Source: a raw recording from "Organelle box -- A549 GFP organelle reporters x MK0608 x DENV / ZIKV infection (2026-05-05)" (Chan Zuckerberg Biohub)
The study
Live human lung adenocarcinoma A549 cells carry one GFP organelle marker and one mCherry virus reporter. Wells combine MK-0608, an inhibitor of viral genome replication, or DMSO vehicle with no infection or the virus matching the reporter. Fields were imaged in 3D every 6 h on a spinning-disk confocal.

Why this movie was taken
It is one of 16 fields of well F3, uninfected with 30 µM MK-0608, a drug-only condition to set beside uninfected DMSO (F2) and Zika DMSO (F4). Top left: GFP-TOMM20, mitochondrial outer membrane (maximum projection, perhaps not spanning full cell depth). Top right: label-free phase, one plane. Bottom left: mCherry pAL17, the Zika translocation sensor; from general knowledge, such sensors are ER-anchored and enter the nucleus once cut by viral protease. Bottom right: merge, GFP green, mCherry magenta. Four frames, at 0, 6, 12 and 18 h after the first; drug timing is not given. Scale 0.353 µm per pixel. Gamma 0.7, fixed contrast, bright parts can saturate; no bleaching, drift or focus correction. Cells can move, divide or detach unseen between frames, and fields may overlap.

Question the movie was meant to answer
In uninfected cells given MK-0608, do the mitochondria, the sensor's distribution or the cell layer change over 18 h, and if so how?

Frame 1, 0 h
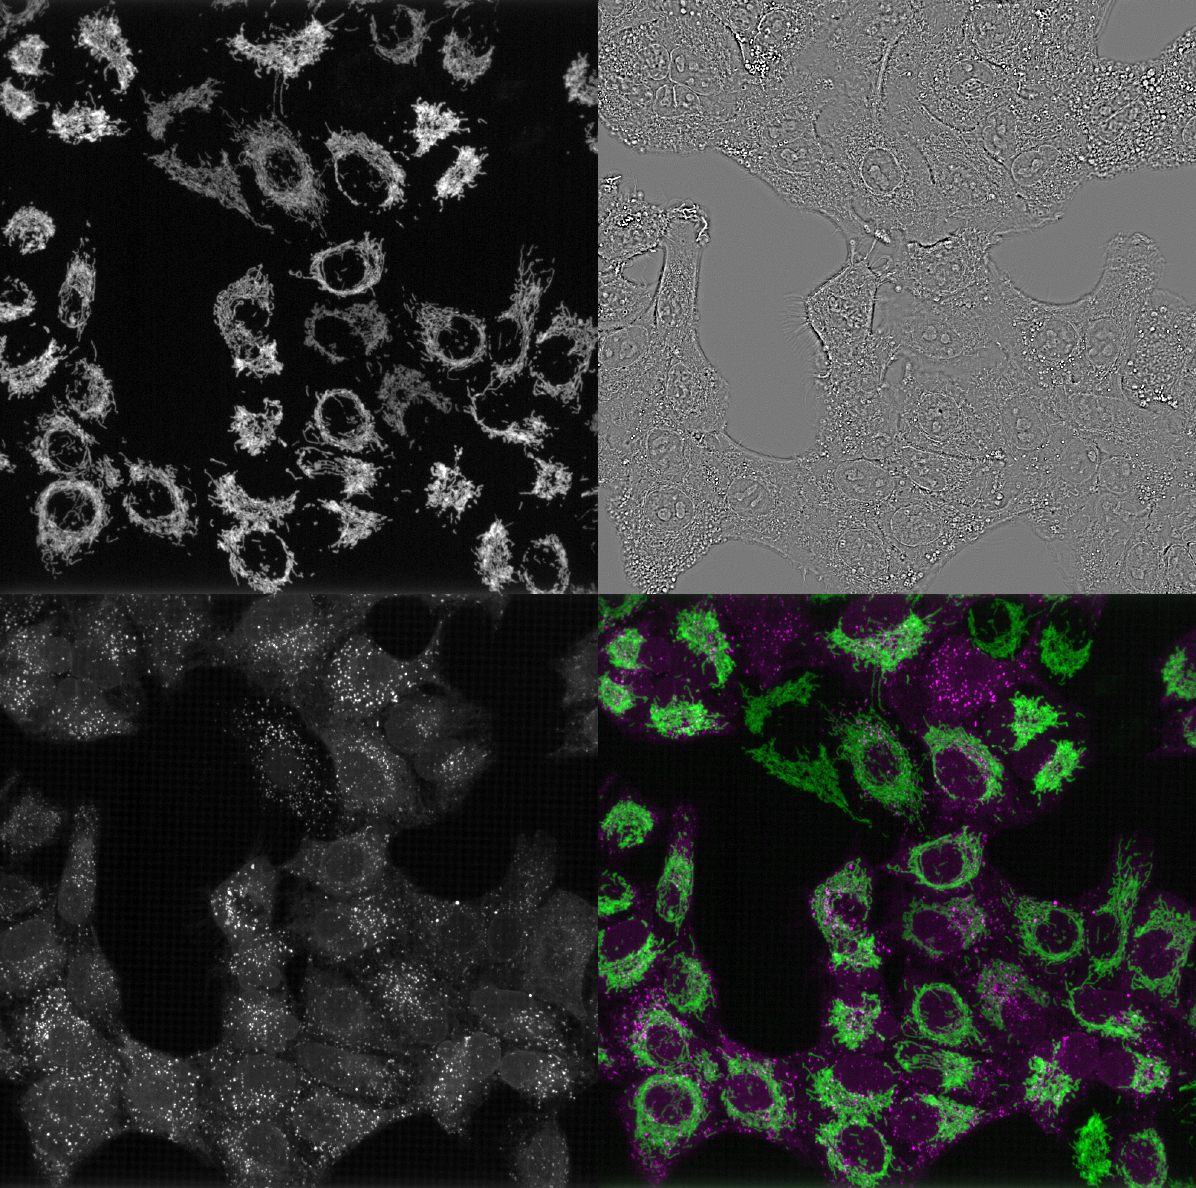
These A549 cells, an epithelial line from human lung adenocarcinoma, are growing as an incomplete sheet. The well tests whether MK-0608 itself disturbs them. MK-0608 is a nucleoside analogue that, once phosphorylated in the cell, stops viral RNA polymerases; related 2'-C-methyl nucleotides also inhibit human mitochondrial RNA polymerase in the test tube (PMC3499576), so mitochondria are a sensible place to look for side effects.

At this first time point the mitochondria look healthy: TOMM20 outlines thin, often branching tubules packed around the nuclei, with strands reaching into the periphery and little widespread fragmentation or swelling. TOMM20 brightness varies between cells, probably through unequal reporter expression. Most cells are spread and joined, with distinct nuclei and nucleoli in phase. One beside the large gap is angular and sharply outlined, fringed by fine fibres, and its centre excludes both sensor and mitochondria where flat cells have an evenly filled nucleus. It is probably in or near mitosis, held by retraction fibres.

The Zika sensor should stay uncut without viral protease. It forms a faint haze plus many puncta, perhaps lysosomes or aggregates, in most cells; a few cells lack it, including two dim-TOMM20 neighbours at the gap. Most nuclei roughly match their cytoplasm and some slightly exceed it, so a nuclear haze belongs to the uninfected baseline, possibly from sensor above and below the nucleus or freed mCherry. Drug exposure time is unknown, so this may not be a pre-drug state.

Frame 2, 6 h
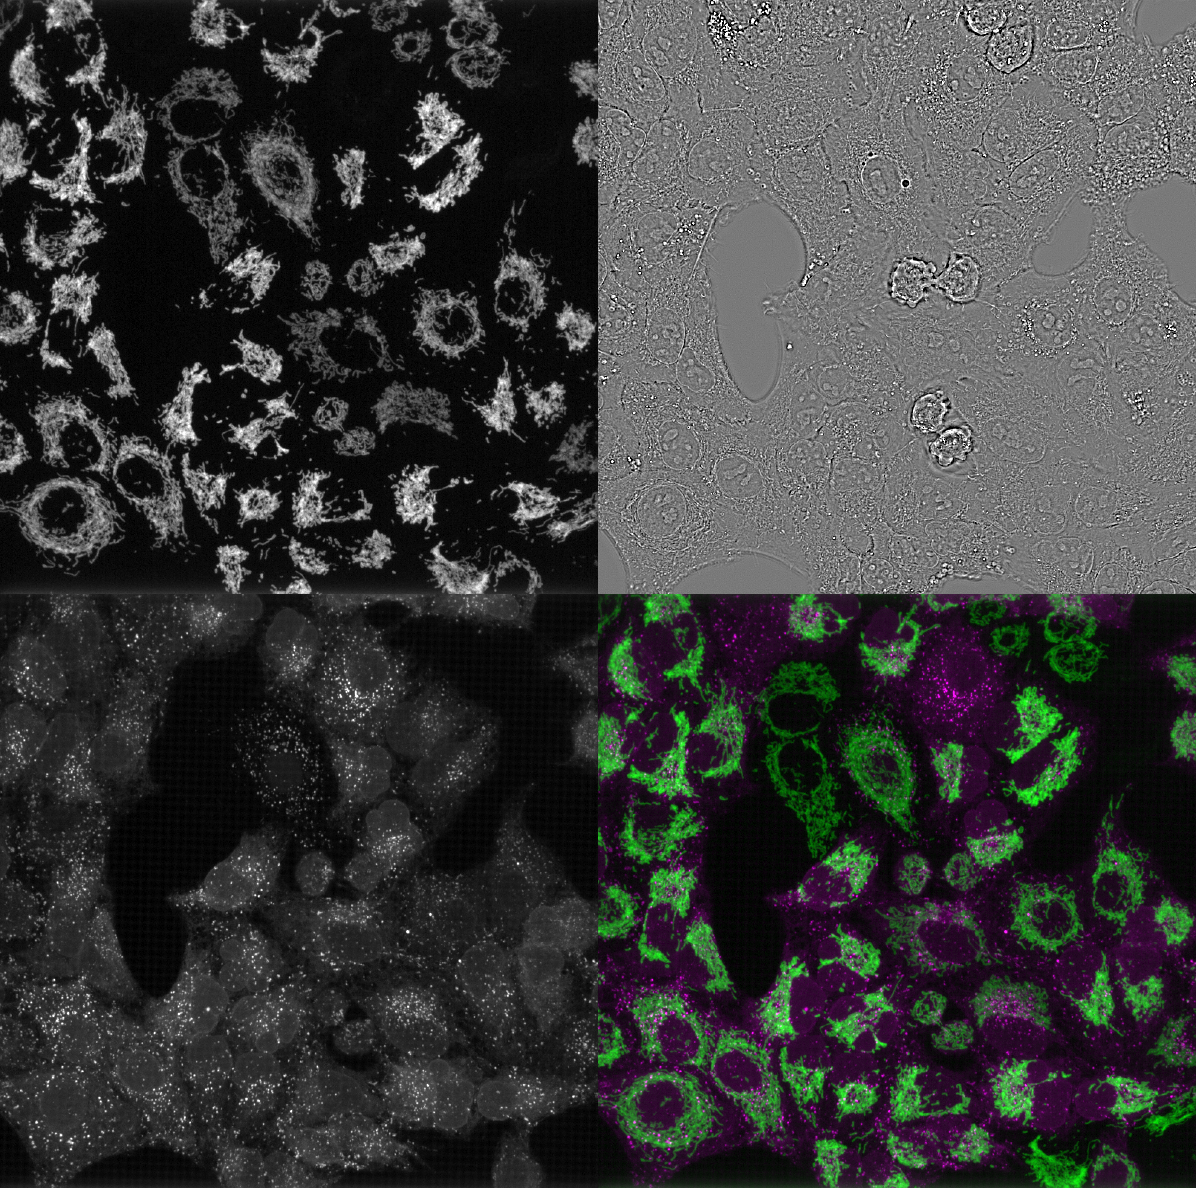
The cell layer is filling in, through both spreading and division. Cells have advanced into the bare areas, which fell from about 14% to 5% of the field: the large gap has shrunk to a narrow oval, and those near the upper edge and bottom are smaller. Three closely paired sets of rounded cells, each cell with its own small, compact TOMM20 network, are probably daughters just finishing cytokinesis that have not yet reflattened. So MK-0608 is not stopping all cells from completing mitosis, though the rate needs the DMSO well.

Mitochondria remain tubular and mostly perinuclear. Their apparent thickness and the share of short pieces are essentially as at 0 h, so there is no sign of fragmentation, swelling or collapse.

The sensor keeps its haze and puncta. The typical nucleus still matches its cytoplasm, with a few slightly brighter and no viral protease to account for them. The dim-TOMM20 cells beside the gap still show almost no sensor, probably through low expression. A large neighbour, also dim in TOMM20, has gained two round, dark-centred bodies beside its nucleus, possibly lipid droplets or vacuoles.

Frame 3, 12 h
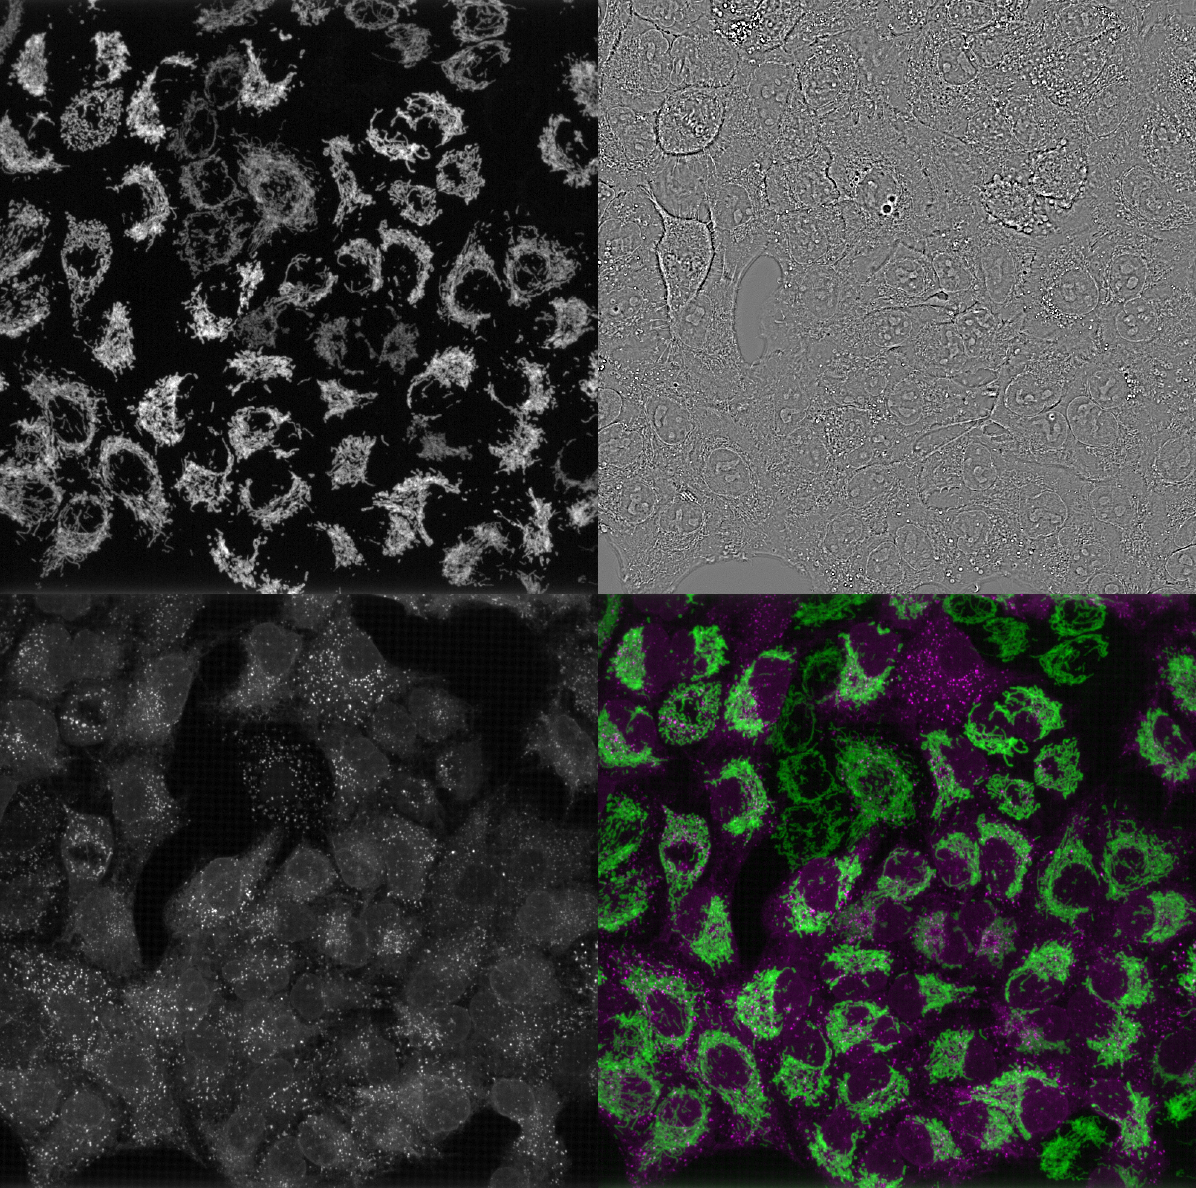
The cells continue to close the sheet: the central gap has narrowed from an oval to a slim crescent and the gaps toward the right have filled, although bare area persists at the lower edge. The rounded pairs seen at 6 h are gone. Where the central pair sat, flattened neighbours now carry crescent-shaped TOMM20 networks, so those daughters have probably respread. A new pair of granular, partly rounded cells with small, matching networks suggests another recent division.

Near the left side, two more cells have drawn up, one rounded and one angular, with sharp outlines and fibres to the substrate. Their centres exclude the sensor and most mitochondria, and neither shows the clear nuclear outline and nucleoli of flat cells, so both are probably in mitosis with condensed chromosomes. Their speckled mitochondria fit that reading, because mitotic kinases drive mitochondrial fission (PMC8595210). Proliferation therefore apparently continues under MK-0608.

Elsewhere mitochondria remain tubular and perinuclear, without general fragmentation. The large dim-TOMM20 cell now holds more of its dark-centred bodies, about ten against four at 6 h, yet keeps its network.

The sensor keeps its puncta and weak haze, with no obvious rise in nuclear signal. Its dark zones still include areas that phase shows are covered by cells, supporting low expression there.

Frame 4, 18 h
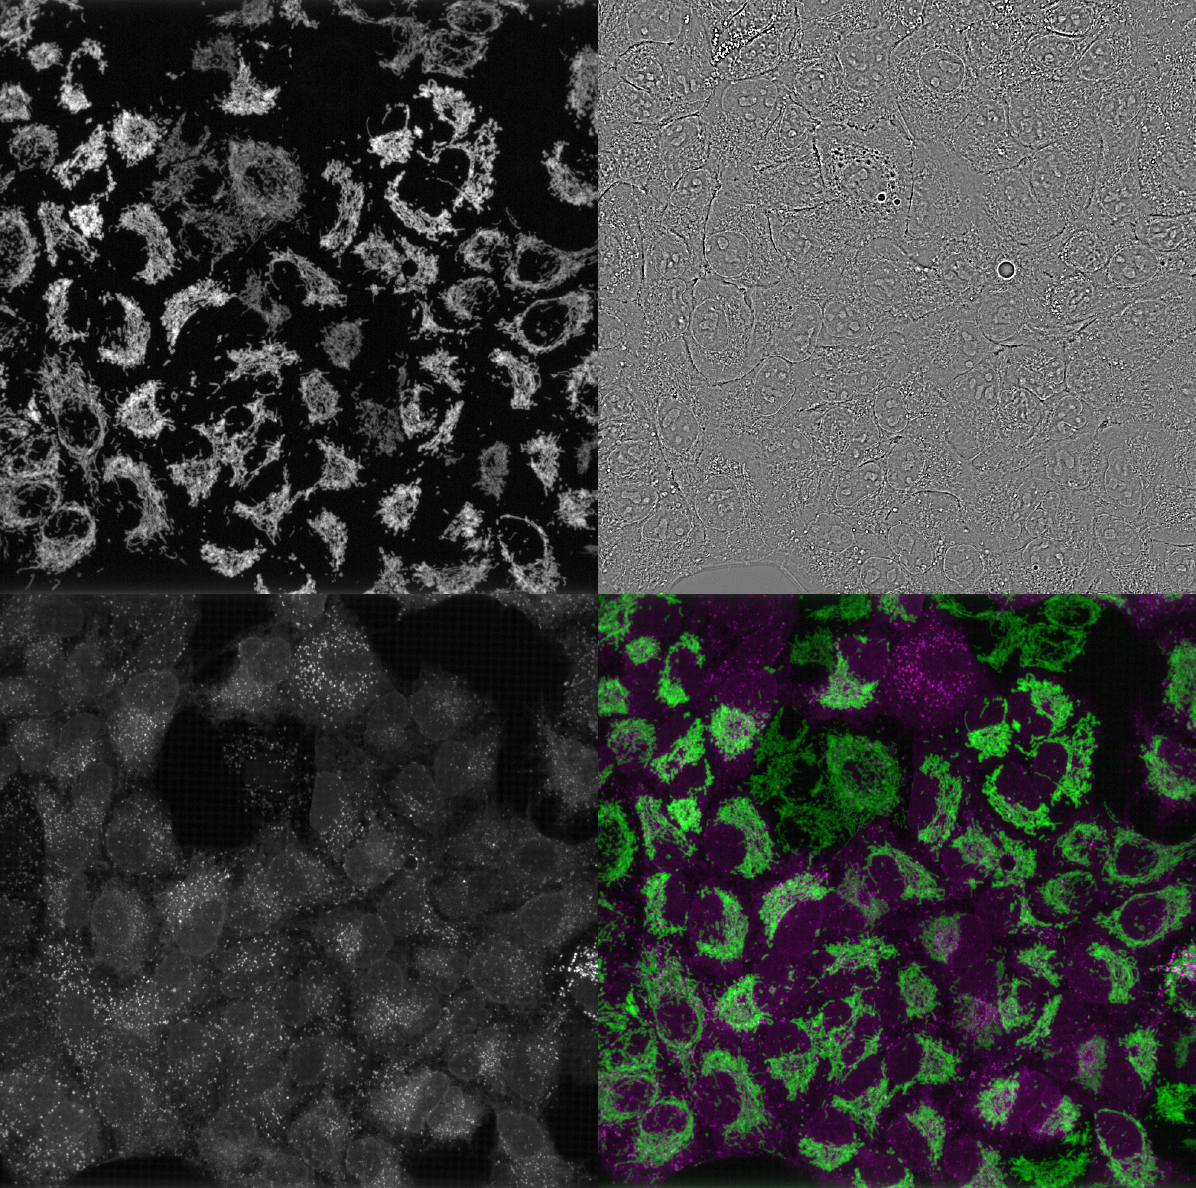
The sheet is now almost closed: cells have covered the central gap, leaving only a shrinking bare patch at the lower edge. The granular pair seen at 12 h has gone from its place, where flat cells now carry curved TOMM20 networks around their nuclei, so those cells probably respread after division. Both sharply outlined cells on the left have also gone. Flattened cells with nucleoli occupy their places, as expected if they completed mitosis, though neither division was seen.

Mitochondria remain tubular, many gathered in crescents beside the nucleus, without general fragmentation. The large dim-TOMM20 cell has accumulated still more round, dark-centred bodies, perhaps lipid droplets or vacuoles, but keeps an extensive network.

The sensor shows no field-wide nuclear rise: the typical nucleus still matches its cytoplasm. Puncta are dimmer than at 0 h, but about as densely spread through the cells. A bright cluster at the right edge lies beside the nucleus of a flat cell with little haze and tubular mitochondria, so it is probably a local accumulation in that cell rather than debris. Over 18 h the main change is growth towards confluence. Any subtler drug effect needs the DMSO comparison.

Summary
A549 cells form a sheet by spreading into bare ground and dividing, and both continued in 30 µM MK-0608. At 0 h the sheet was incomplete, about 14% bare, with TOMM20 marking tubular, often branching mitochondria; one angular cell at the gap was probably in or near mitosis. By 6 h about 5% was bare and three rounded pairs, each cell with its own compact network, were probably finishing cytokinesis. By 12 h these pairs had gone, flat cells occupied their places, another granular pair suggested a further division, and two sharply outlined cells with sensor-dark centres were probably in mitosis. By 18 h the sheet was nearly closed except for a patch at the lower edge, and flat cells stood where the dividing ones had been. Mitochondria stayed tubular throughout. The Zika sensor kept a weak haze and puncta, with most nuclei matching their cytoplasm and some slightly brighter. No viral protease is present to cut it, so this is background. The growth shows that the drug did not stop these cells from dividing and spreading, although it might still slow them.

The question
The movie answers partly. The cell layer clearly changes, moving towards confluence across all four frames, with division best supported at 6 and 12 h. Mitochondria show no general fragmentation, swelling or collapse: tubule thickness and the share of short pieces barely change and stay close to uninfected DMSO fields, while short pieces increase in a Zika field. More networks look crescent-shaped late on, but this was not reliably measured, and DMSO fields contain both rings and crescents. The sensor shows no field-wide nuclear gain: the typical nuclear-to-cytoplasmic ratio stays near 1 (0.93 at 0 h, 0.96 at 18 h), as in DMSO at 18 h, against about 5 in selected bright nuclei of the Zika field. Its puncta lose nearly half their contrast by 18 h, but puncta also dim in DMSO, so the drug is not needed to explain it; bleaching is possible. Gaps close in the DMSO fields too. No change here can be assigned to MK-0608, but a small effect is not excluded: one well per condition, fields of different starting density, unknown drug timing, and TOMM20 shape does not report respiration or mitochondrial transcription.

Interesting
1. A large, dim-TOMM20 cell shows no dark-centred round bodies at 0 h, about four at 6 h, ten at 12 h and fifteen at 18 h, while keeping its network. Progressive accumulation is fairly certain, but lipid droplets, vacuoles or a drug effect are guesses. Lipid and lysosome dyes, with counts against DMSO, would test them.

2. The same cell has little cytoplasmic haze, yet puncta and an even nuclear signal are present at all four times. Its nucleus is roughly four to six times its cytoplasm, a ratio like that of infected nuclei, but several-fold dimmer than theirs and fading. A ratio alone would call this uninfected cell infected. Freed mCherry or autofluorescence could explain it; mCherry is known to persist in lysosomes (PMC3931630), so the puncta may be remnants. Image sensor-free cells in the same channel and co-stain for LAMP1.

3. Neighbouring cells with dim TOMM20 and almost no sensor persist beside it, increasing from two at 0 and 6 h to about four at 12 h. They could be a family inheriting low expression, but lineages were not followed. Elsewhere one cell has strong sensor with almost no TOMM20, so the two reporters can vary independently. Imaging every 10–15 minutes with a nuclear marker, then sorting and regrowing dim cells, would test inheritance.

